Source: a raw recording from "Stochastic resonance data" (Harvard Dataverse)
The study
Single rabbit sinoatrial node (heart pacemaker) cells were held under perforated-patch current clamp while calcium fluorescence was imaged. Sine-wave or noise currents of different amplitudes were injected to examine the role of stochastic resonance in these cells.

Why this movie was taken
It is one of forty recordings, some possibly repeat trials on one cell, and was not chosen for what it shows. No current is injected for 0-10 s (frames 1-250), the movie's own baseline; 12.5 pA white-noise current is injected through the patch pipette for 10-20 s (frames 251-500). No drug is listed. Left: calcium indicator fluorescence (dye not recorded), grey, fixed contrast. Right: same field as smoothed dF/F, black 0 to white 0.14, relative to each pixel's slowly varying 25th percentile; movement or focus shifts also show here. Whole recording: 500 frames, 40 ms each, each averaging 4 camera frames (100 per second, inferred), binned 2x2, so faster events are blurred. Pixel size is unknown and voltage is not shown. Other cells or debris may be in view; a straight horizontal background step or fine grid is probably a camera artefact. Brightness is not comparable between movies.

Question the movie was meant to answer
Does calcium signalling in the cell, in timing, location or extent, differ between the baseline and the noise period, or not?

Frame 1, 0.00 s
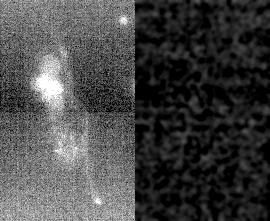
The subject is an isolated rabbit sinoatrial node cell, held under perforated patch so that its cytoplasmic signalling machinery stays largely intact. In other work on such cells, ryanodine receptors in the sarcoplasmic reticulum release small local calcium puffs during diastole. Sodium-calcium exchange extrudes this calcium and carries inward current, which works with HCN and calcium channels to bring the membrane to threshold. L-type calcium entry then triggers release across the cell, and SERCA refills the store. Some isolated cells do not fire, showing only local releases or none. The experiment asks whether weak noise current, starting at 10 s, changes calcium signalling by helping subthreshold fluctuations reach threshold; voltage is not recorded here, so firing can only be inferred.

At this moment the cell is in its uninjected baseline and appears quiet: dF/F shows only faint mottling that does not follow the cell's outline, so neither a cell-wide transient nor a clear local release stands out. Resting indicator is concentrated in one very bright body, with a dimmer granular region and a thin process farther along. This probably reflects thickness, dye loading or compartmentalised dye rather than higher calcium, and the parts may not all belong to one cell. One frame cannot separate dormancy from a pause between beats.

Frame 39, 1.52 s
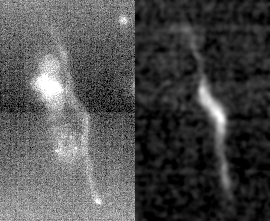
The cell is spontaneously active before any noise current. Calcium rises twice in the slim, bent strand beside the bright body, so this strand is the active pacemaker cell rather than the "thin process" I described, and the earlier quiet was a pause, not dormancy. The bright body and granular region show no matching rise and are probably another cell or debris.

The two events differ in extent. At 0.24 s the rise is strong but confined to the middle of the cell, strongest at the bend, and it is gone by 0.52 s. This fits a large local ryanodine-receptor release, or a wave caught partway. At 1.52 s calcium is up along nearly the whole cell, weaker toward the ends, as expected if an action potential opened L-type channels and triggered release throughout, though a spreading wave is possible. Between them dF/F stays at background in the frames sampled, consistent with SERCA and sodium-calcium exchange having cleared the calcium.

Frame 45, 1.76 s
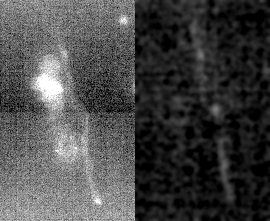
The pacemaker cell completes a cell-wide calcium transient and clears most of it, returning toward diastole. At 1.52 s calcium was rising, led by the bend and its upper flank; one frame later both arms had joined, and the cell stayed high through about 1.60 to 1.64 s. Near-simultaneous recruitment of both arms is too fast for an ordinary calcium wave in a cell of typical length, which strengthens the case for an action potential opening L-type channels and triggering ryanodine receptors throughout. Mid-cell release had begun at about 1.44 s, roughly 0.1 s before the arms rose, so it probably was a late diastolic local release helping to bring on the beat.

Calcium then falls steeply, leaving only faint traces in the arms and a spot at the bend by 1.76 s, probably through SERCA reuptake and sodium-calcium exchange. The flank just above the bend dims earlier than the upper arm.

The 0.24 s event was different in kind. Its calcium spread from the upper flank to the bend and lower flank over about 0.15 s, then died away while the arms stayed close to background. It was a local release, or a short stalled wave, that failed to recruit the cell.

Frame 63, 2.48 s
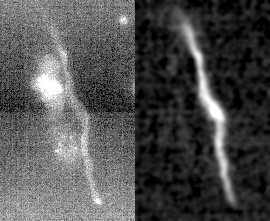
The pacemaker cell passes through a full diastole and fires its next cell-wide transient, still with no injected current. The last traces in the arms and at the bend are gone by 1.88 s, and no release stands out through 2.28 s while SERCA is probably reloading the store and ryanodine receptors recover. At 2.36 s calcium rises weakly at the bend alone; by 2.40 s release there is strong and reaches both flanks while the arms are still at background. By 2.48 s it is high along the whole cell, strongest at that site.

The bend has led again, and here a distinct local stage separates it from the beat. That fits a late diastolic ryanodine-receptor release, whose calcium would drive inward sodium-calcium exchange current and help reach threshold. A uniform rise merely easier to detect in a thicker middle would not leave the arms flat while the bend is already near its peak.

The arms fill about 0.9 s after they did in the last beat. The mid-cell releases that opened the three events so far are about 1.3 and 0.9 s apart, so the baseline rhythm is uneven.

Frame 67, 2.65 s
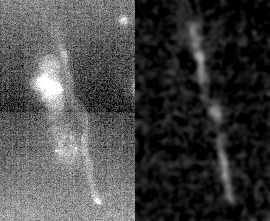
The pacemaker cell finishes this beat by clearing calcium unevenly, repeating the pattern of the previous beat. The arms reach full strength by about 2.53 s, just after the middle. Calcium then falls first on either side of the bend, from 2.57 s, while both arms stay high; by 2.65 s only weak traces remain in the arms and at the bend. SERCA and sodium-calcium exchange probably do most of this clearing. The mid-cell flanks may clear earlier because release began earlier there or because uptake is stronger. The lingering spot at the bend could be the nucleus, which often loses calcium slowly in other cells, or a site of prolonged release.

The upper end swings slightly sideways during the transient, which fits weak contraction, so part of its dF/F change may be movement.

Two beats of similar extent and decay, before any noise, strengthen the case for regenerative, action-potential-driven release.

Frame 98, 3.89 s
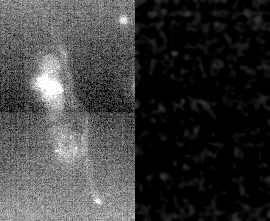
The pacemaker cell goes through another diastole and then makes a strong calcium release that fails to become a beat. Calcium is back at background by 2.85 s. At 3.05 s a faint, compact rise appears at the bend itself, probably opening ryanodine receptors. Over the next 0.15 s it strengthens to nearly the mid-cell level of a full beat and spreads outward to both flanks, as expected when release at one cluster triggers its neighbours by calcium-induced calcium release (in rabbit cells such releases are described as locally propagating sparks, PMC11592670).

The spread then stalls. By 3.25 to 3.29 s it has reached the inner part of the lower arm, but only at about a third of a beat's strength, and most of the upper arm barely changes. Everything is close to background by 3.37 s. The slow outward progress and incomplete reach fit a local calcium wave, not an action potential with full release; a depolarisation too weak to trigger the arms cannot be excluded without voltage.

This release starts about 0.7 s after the one that opened the last beat, so the local release cycle carries on even though this turn of it is not followed by a cell-wide transient. The cell is quiet at 3.69 and 3.89 s.

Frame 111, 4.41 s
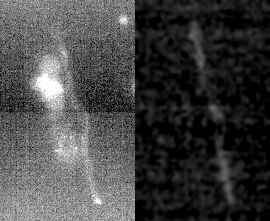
The pacemaker cell fires another baseline beat and has nearly cleared it, after a diastole with no distinct release through 4.05 s. At 4.09 s a local release appears at the bend, and by 4.13 s it fills the bend and its flanks while the arms are still near background. At 4.17 s the middle is very high and both arms are faintly raised almost to their tips. That low rise along the whole length fits an action potential opening L-type channels everywhere, with release developing faster mid-cell, better than a wave spreading outward from the bend. The early release probably helped to bring it on through sodium-calcium exchange current.

The arms are fully recruited by 4.25 s. By 4.33 s the bend is fading while the arms stay high, and by 4.41 s only weak traces remain, repeating the earlier mid-cell-first clearing.

This beat starts much as the 3.05 s release did, with similarly strong mid-cell calcium, yet here the whole cell follows. Size of the local release alone therefore does not decide whether a beat results; membrane state or store refilling may. The arms were last recruited about 1.7 s earlier, twice the usual spacing, because the release in between failed to recruit them.

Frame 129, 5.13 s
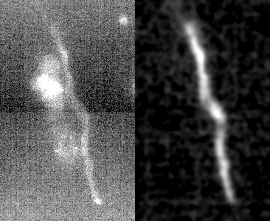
The pacemaker cell completes another diastole, then shows its clearest two-stage activation so far: a strong local release that is followed by a cell-wide transient. Calcium is back at background by 4.53 s, and almost nothing rises above noise through 4.89 s. At 4.93 s release begins on the upper flank of the bend; by 5.01 s it is very high at the bend and spreading into both flanks while both arms remain near background. By 5.13 s calcium is high almost from tip to tip.

The upper flank gives the best evidence for two separate triggers. Its first release has fallen by more than half at 5.09 s, and then it rises again together with both arms at 5.13 s. A single passing wave would not do that. The first rise is probably diastolic ryanodine-receptor release; the second fits an action potential opening L-type channels along the whole cell. Sodium-calcium exchange during the first probably helped trigger the second. Both arms light along their lengths together within about 0.1 s, which also argues against a wave from the bend.

The beat follows the last by about 0.9 s.

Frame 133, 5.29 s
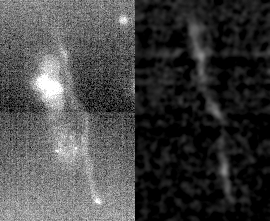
The pacemaker cell finishes this beat and clears most of its calcium, with the middle again recovering ahead of the arms. The arms stay high through about 5.21 s, while the bend is already dimming and the flank just below it has fallen further. Calcium then drops along the whole cell, leaving weak traces in both arms and at the bend by 5.29 s. SERCA and sodium-calcium exchange probably drive this fall, though the clipped dF/F scale can hide the start of decay and make it look abrupt.

Earlier release is only part of the explanation for the early clearing. The upper flank released first in this beat but was activated a second time with the arms, and it now fades along with them. The lower flank released last before the beat, just before the arms joined, and shows no second rise; it empties first. That fits ryanodine receptors, or their local store, still being refractory there when the action potential arrived. Neither idea explains the residue at the bend, which suggests slow nuclear exchange or prolonged release.

A compact spot in the upper arm outlasts its surroundings through 5.25 s. This could be a dense release site, but the upper end also shifts slightly, so contraction may contribute.

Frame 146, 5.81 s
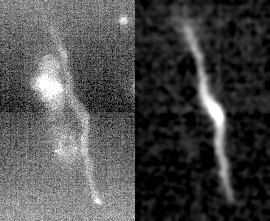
The pacemaker cell clears the last beat, rests, then fires again from a localised start, and sooner than before. Calcium is at background along the whole cell by 5.41 s and stays there through 5.69 s. At 5.73 s a single compact release appears on the upper flank of the bend with both arms still silent, and by 5.81 s calcium is up to both tips, highest around the bend. This is probably late diastolic ryanodine-receptor release driving sodium-calcium exchange current, followed by an action potential; recruitment of both arms within 0.08 s again argues against an ordinary wave.

The release begins slightly above the spot at the bend that lingered at 5.29 s, so this starting site and the lingering spot differ. The releases at 2.36 and 3.05 s, however, began at the bend itself, so that spot can also release calcium, and prolonged release there remains as possible as slow nuclear exchange.

This beat comes only about 0.7 s after the last, so the interval between beats varies without any injected current.

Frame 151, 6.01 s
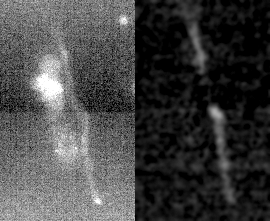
The pacemaker cell completes this early beat and clears most of its calcium. Both arms reach full strength by about 5.85 s, stay high to about 5.93 s, then fall together, leaving weak traces in the arms and a spot at the bend by 6.01 s. Despite the roughly 0.7 s interval, the arms brighten as much and for about as long as in earlier beats, so the store had probably reloaded enough.

The upper flank of the bend, where release began, dims first, already by 5.85 s, while the lower flank stays continuous with its arm. In the previous beat the lower flank emptied further, having released just before the arms joined. This shift fits a rule in which the patch that releases before the beat does not release again with it and so clears early, over a fixed zone of strong uptake; slight sideways movement during contraction could exaggerate the gap.

The bend residue returns wherever release began, consistent with slow nuclear exchange or with continuing release there, and the upper-arm spot also outlasts its surroundings once more.

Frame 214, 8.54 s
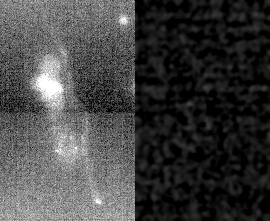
The pacemaker cell keeps its local release cycle going without injected current, but no longer turns it into beats: three releases occur around the bend and none recruits the cell. The first, from about 6.37 s, starts on the upper flank, becomes as strong as the releases that opened earlier beats, and spreads through the bend to the lower flank by 6.53 s. The arms then show only a faint rise, weaker than a fifth of a beat, and calcium is cleared by about 6.75 s. The second, from 7.25 s, takes the same path, upper flank first and the bend about 0.05 to 0.1 s later, and fades by 7.5 s with both arms silent. The third, at 8.06 to 8.26 s, is much weaker and appears at two separate places, the bend and the innermost lower arm, so diastolic release is not restricted to one site.

The releases are about 0.8 s apart, close to the spacing of the earlier ones, so the calcium cycle itself has hardly slowed. What fails is probably the step from local release to whole-cell release: sodium-calcium exchange current may not bring the membrane to threshold, or a depolarisation may come without triggering the arms. Voltage would be needed to tell these apart. The decreasing size of the three releases could reflect a less filled store.

The cell is quiet at 6.85, 7.70 and 8.54 s. This failure develops entirely in baseline, so it cannot be an effect of the noise current.

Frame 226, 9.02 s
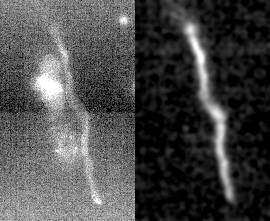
The pacemaker cell fires another baseline beat, and its start is caught in three stages. Nothing stands out through 8.78 s. At 8.86 s one compact release appears on the upper flank of the bend; by 8.94 s it has lengthened both up the flank and down to the bend, and both arms, the lower slightly more, are faintly raised. By 9.02 s calcium is high from tip to tip.

The local lengthening is probably ryanodine receptors recruiting neighbours through calcium-induced release. The faint, extended rise in the arms probably marks action-potential-driven L-type entry already under way, and both arms then fill too quickly for that slow spread to explain. The starting flank is already dimmer than the upper arm, again fitting earlier release and earlier decay.

This is the first cell-wide transient for about 3.2 s, after three releases that stayed around the bend. The cell can therefore recover the step from local release to a beat spontaneously, and a gap of several seconds between beats is within its baseline behaviour.

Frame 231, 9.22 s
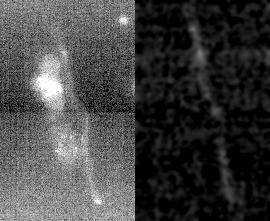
The pacemaker cell completes this beat and returns almost to diastolic calcium, with the same course as earlier baseline beats. Both arms are fully recruited by about 9.06 s and stay high to about 9.10 s. The upper flank of the bend, where release began, is already fading then and is clearly dimmer by 9.14 s, while the upper arm remains high. Calcium then falls along the whole cell, probably through SERCA and sodium-calcium exchange, leaving weak traces in the arms and a spot at the bend by 9.22 s.

Early clearing at the starting flank again fits earlier release. But the lower flank also empties before its arm, so some stronger mid-cell uptake cannot be excluded.

The upper-arm spot outlasts its surroundings again and lies where resting indicator is also locally brighter. It may therefore be a fixed thickening or dye-rich structure moving with contraction, rather than a dense release site as I suggested.

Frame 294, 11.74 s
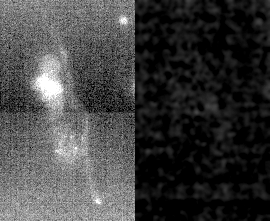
The pacemaker cell crosses from baseline into the noise period, which starts at 10 s, still releasing calcium around the bend but producing no cell-wide transient on either side of the change. The last baseline release, at 9.58 to 9.86 s, is strong and runs from the upper flank through the bend to the lower flank. The arms rise only faintly at about 9.70 s, so it fails to recruit the cell. It began about 0.7 s after the release that opened the last beat.

Under noise, small releases continue. Compact ones appear on the upper flank at 10.50, 11.10 and 11.62 s, and weaker ones at the bend at 10.74 and 11.26 s, each following an upper-flank release by about 0.2 s. Their site is the baseline one, but they reach only about a third to a half of the strength of most baseline releases, resembling the weak 8.10 s event. Only trace signal appears in the arms, at about 11.2 s. Ryanodine receptors are therefore active but recruit fewer neighbours, perhaps because the store is less filled or because injected current alters the membrane's calcium entry.

By 11.74 s the last of these has nearly faded. Loss of whole-cell recruitment cannot be credited to the noise from these frames, since the 9.58 s release had already failed without it.

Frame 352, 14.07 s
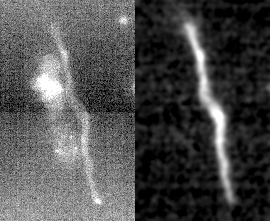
The pacemaker cell continues its small local releases and then fires its first cell-wide calcium transient under noise. A faint release at the bend at about 12.02 s is followed by a compact one on the upper flank at 12.67 to 12.79 s. A broader one at 13.03 to 13.23 s spreads from the upper flank to the bend, and as it fades a faint rise runs along both arms at about 13.15 to 13.2 s. That arm signal could be a weak depolarisation opening a few L-type channels without triggering release, or a fading wave. So the cell is not silent here; local release goes on while whole-cell release fails.

At 13.99 s a stronger compact release appears on the upper flank with the arms still near background. One frame later both arms are rising together along their lengths, and by 14.07 s calcium is high from tip to tip. This repeats the baseline sequence: local ryanodine-receptor release, probably sodium-calcium exchange current, then an action potential that opens L-type channels and triggers release throughout.

This is the first cell-wide transient for 5.0 s, longer than the 3.2 s gap in baseline. Noise has not abolished coordinated release or moved its starting site, but a failure of recruitment that had begun before the current makes its role in the long gap uncertain.

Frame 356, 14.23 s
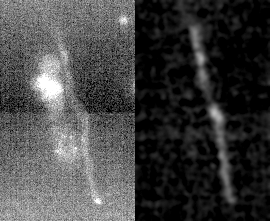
The pacemaker cell completes this beat under noise and clears most of its calcium, much as in baseline. Calcium was still rising at 14.07 s: both arms brighten slightly to about 14.11 s and hold to 14.15 s, so ryanodine-receptor release was then still matching or outpacing removal. From 14.19 s calcium falls along the whole cell, probably through SERCA and sodium-calcium exchange, leaving reduced signal in the arms and a stronger spot at the bend by 14.23 s.

The upper flank of the bend weakens by 14.15 s while both arms are still high, and is nearly empty by 14.23 s. Release began there, so this again fits early release followed by early clearing, though sideways movement during contraction could contribute. The lower flank stays joined to its arm, as in the 5.81 s beat.

In this one beat, noise has not visibly altered extent, duration or clearing pattern. The strand's unclipped fluorescence rises about as far in both arms as in baseline beats and stays above half-maximum for about 0.17 to 0.18 s, within the baseline range. Once the cell is recruited, then, its store delivers a transient of normal size.

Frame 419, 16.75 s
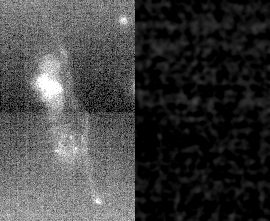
The pacemaker cell goes back to local releases that do not become beats. At 14.59 s, about 0.6 s after the release that opened the last beat, calcium rises on the upper flank and spreads to the bend, nearly as strongly as the releases that opened baseline beats. It fades by about 14.87 s with both arms silent. A second, moderate release appears at 15.63 s, at the bend and upper flank together, strongest on the flank by 15.71 s and gone by about 15.83 s, with only a trace in the arms.

Ryanodine-receptor release therefore still uses its baseline site under noise, and its failure to spread is observed directly: every frame between the releases and after them shows the arms at or near background. The probable fault lies in reaching threshold or in triggering the arms, not in the starting release alone, since the 14.59 s one was strong.

From about 15.9 to 16.75 s the cell is quiet. The strand's diastolic fluorescence is close to that of neighbouring diastoles; it drifts down only a few percent over the recording, so there is no sign of a distinct fall in resting calcium here.

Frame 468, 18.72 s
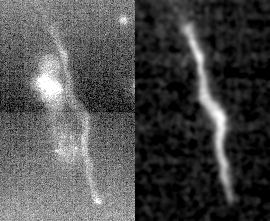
The pacemaker cell makes two more failed local releases and then fires another cell-wide calcium transient under noise. At 16.83 to 17.03 s a compact release on the upper flank reaches weakly to the bend and dies out. At 17.68 to 17.88 s another follows in the same place, and the arms again stay at background, so neither starts a beat. Ryanodine receptors there are still the most active, and the releases come at roughly 0.8 to 1.2 s, so this is not a pause in calcium release but in whole-cell recruitment.

At 18.40 s a small, brief spot appears far out in the lower arm, a rare release away from the middle. At 18.68 s calcium begins to rise along the whole cell almost at once, only slightly ahead at the bend and lower flank, and by 18.72 s it is high from tip to tip. Unlike the other beats, this one has no strong mid-cell release before it. That fits depolarisation reaching threshold by itself and triggering release everywhere; injected noise could have helped, but that is a guess without voltage.

This beat comes about 4.65 s after the previous one. The strand simply brightens with the transient, as in every beat, so its return says nothing about resting calcium during the gap.

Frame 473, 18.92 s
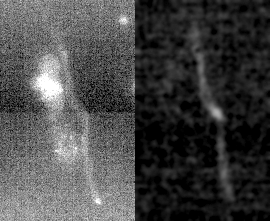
The pacemaker cell finishes this beat under noise and clears most of its calcium, again at about the baseline pace. At 18.72 s calcium was still rising: most of the cell brightens to about 18.76 to 18.80 s, so ryanodine-receptor release still exceeded removal. Calcium then falls, probably through SERCA and sodium-calcium exchange, leaving weak traces in both arms and the usual slower spot at the bend by 18.92 s.

The order of clearing differs from the 14.07 s beat. The lower flank empties first, by 18.88 s, while the upper flank fades along with its arm. This matches the onset: at 18.68 s the bend and lower flank were slightly ahead and the upper flank had no head start, probably because depolarisation triggered release almost everywhere at once. Early clearing thus again follows early release, and a baseline beat also emptied lower-flank first, so the order is not evidence of a noise effect.

The upper arm bows sideways more than in earlier beats, consistent with contraction, and its peak brightness is lower; that movement may account for the lower peak. A faint streak beside the neighbouring body comes and goes with the beat, probably because contraction tugs on it.

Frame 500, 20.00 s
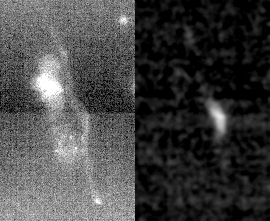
The pacemaker cell clears its last beat, rests, and ends the recording with another strong release at its preferred site. Calcium is at background by 19.08 s. A small, brief spot at the bend at 19.48 s is probably a minor ryanodine-receptor release. At 19.88 s a larger one begins on the upper flank, moves to the bend by 19.96 s and reaches the lower flank by 20.00 s, while the arms remain close to background. Whether it becomes a beat is unseen, because the recording stops.

This release starts about 1.2 s after the last beat did, near the long end of the baseline range.

Overall, the starting site, whole-cell extent and duration of beats look unchanged under noise, and main releases are about as frequent as in baseline, roughly one every 0.85 s in each half. What differs is how far release goes. Six of twelve releases in baseline became cell-wide; under noise two of eleven with a visible outcome did, and most of those that failed were weaker. The decline had begun before the current: after 6 s of baseline only one of five releases became a beat. Spontaneous drift is therefore at least as likely as an effect of noise.

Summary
The slim, bent strand is a spontaneously active pacemaker cell; the bright body and granular region beside it show no matching transients. Its cycle usually begins with calcium release near the mid-cell bend, probably through ryanodine receptors. Sodium-calcium exchange would turn this into inward current, helping trigger an action potential that opens L-type channels and recruits release along both arms. That electrical step is inferred, since voltage is not shown. SERCA and the exchanger then probably clear the calcium, and the cell returns to background.

Many releases do not get that far. In baseline, six became cell-wide transients, with the arms rising at about 1.5, 2.5, 4.2, 5.1, 5.8 and 9.0 s. Six stayed around the bend, starting at about 0.16, 3.05, 6.4, 7.25, 8.06 and 9.58 s. Under noise, two cell-wide transients occurred, at about 14.05 and 18.7 s. Local releases that stayed around the bend started at about 10.5, 11.1, 11.6, 12.7, 13.0, 14.6, 15.6, 16.85 and 17.7 s, with a few still smaller ones between. One more began at 19.88 s, its outcome unseen. The cell is never silent for long; what lapses is recruitment of the whole cell.

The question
Timing of local release and its location do not clearly differ; extent does, but the current cannot be shown to be the cause. Main releases start about every 0.86 s on average in baseline and 0.85 s under noise, with somewhat more scatter under noise. They start at the bend or its upper flank in both periods. When the whole cell is recruited, both tips light up and arm calcium stays above half-maximum for about 0.15 to 0.19 s in either period. Unclipped fluorescence peaks in the arms are similar too, except for a lower upper-arm peak in the last beat, when that arm moved most.

The difference is in how often release spreads. Six of twelve releases became cell-wide in baseline, against two of eleven with a visible outcome under noise, leaving gaps of 5.0 s (straddling the start of noise) and 4.65 s. With so few events this difference is weak (Fisher test, p about 0.2). Releases that stayed local were also smaller under noise, about half the typical baseline size. Both changes began before the current: five of the first seven releases became beats, but only one of the five from 6.4 s to 10 s did, and the weak 8.06 s release was already as small as those under noise. Noise clearly did not add beats here. Spontaneous drift explains the change as well as noise does.

Recording 599, which appears to show the same cell with 62.5 pA noise, supports caution. There the cell fired ten cell-wide transients in its baseline, lapsed into two local releases at about 8.6 and 9.3 s with no current, and fired thirteen more under noise. Such lapses can thus arise without current and end again. Simultaneous voltage, a recovery period and repeated no-current trials would be needed to assign cause.

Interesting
First, release repeatedly starts at the bend or its upper flank. This may mark dense ryanodine receptors, a better-filled store or stronger exchanger coupling. Confidence in the site is high for this recording, but in recording 599 many later beats began near the upper end, so the site is not fixed. Ryanodine-receptor and exchanger staining, with faster imaging, could test its cause.

Second, a strong local release need not produce a beat. The 0.16, 3.05, 6.4 and 9.58 s releases were about as large mid-cell as those that led to beats, and some spread partway before stalling. Conversely, the 18.7 s beat had almost no local stage. Membrane state may therefore decide the outcome as much as release size. In guinea-pig pacemaker cells that do not fire, local releases are small and disorganised and membrane currents are reduced (PMC8063038), so a weakening of both could underlie the lapse here. Voltage recording, and a caffeine test of store content during a lapse, would separate failure to reach threshold from failure to trigger the arms.

Third, patches that release just before a beat often clear early, and in the 5.1 s beat the upper flank released, fell and rose again with the arms while the lower flank did not. This suggests two separate triggers and a brief local refractory period. A spot at the bend lingers after beats; it may be the nucleus, where calcium decays more slowly in other heart cells (PMC10046765), but small releases also arise there, so confidence in that is low. A nuclear stain and blocked contraction would help.

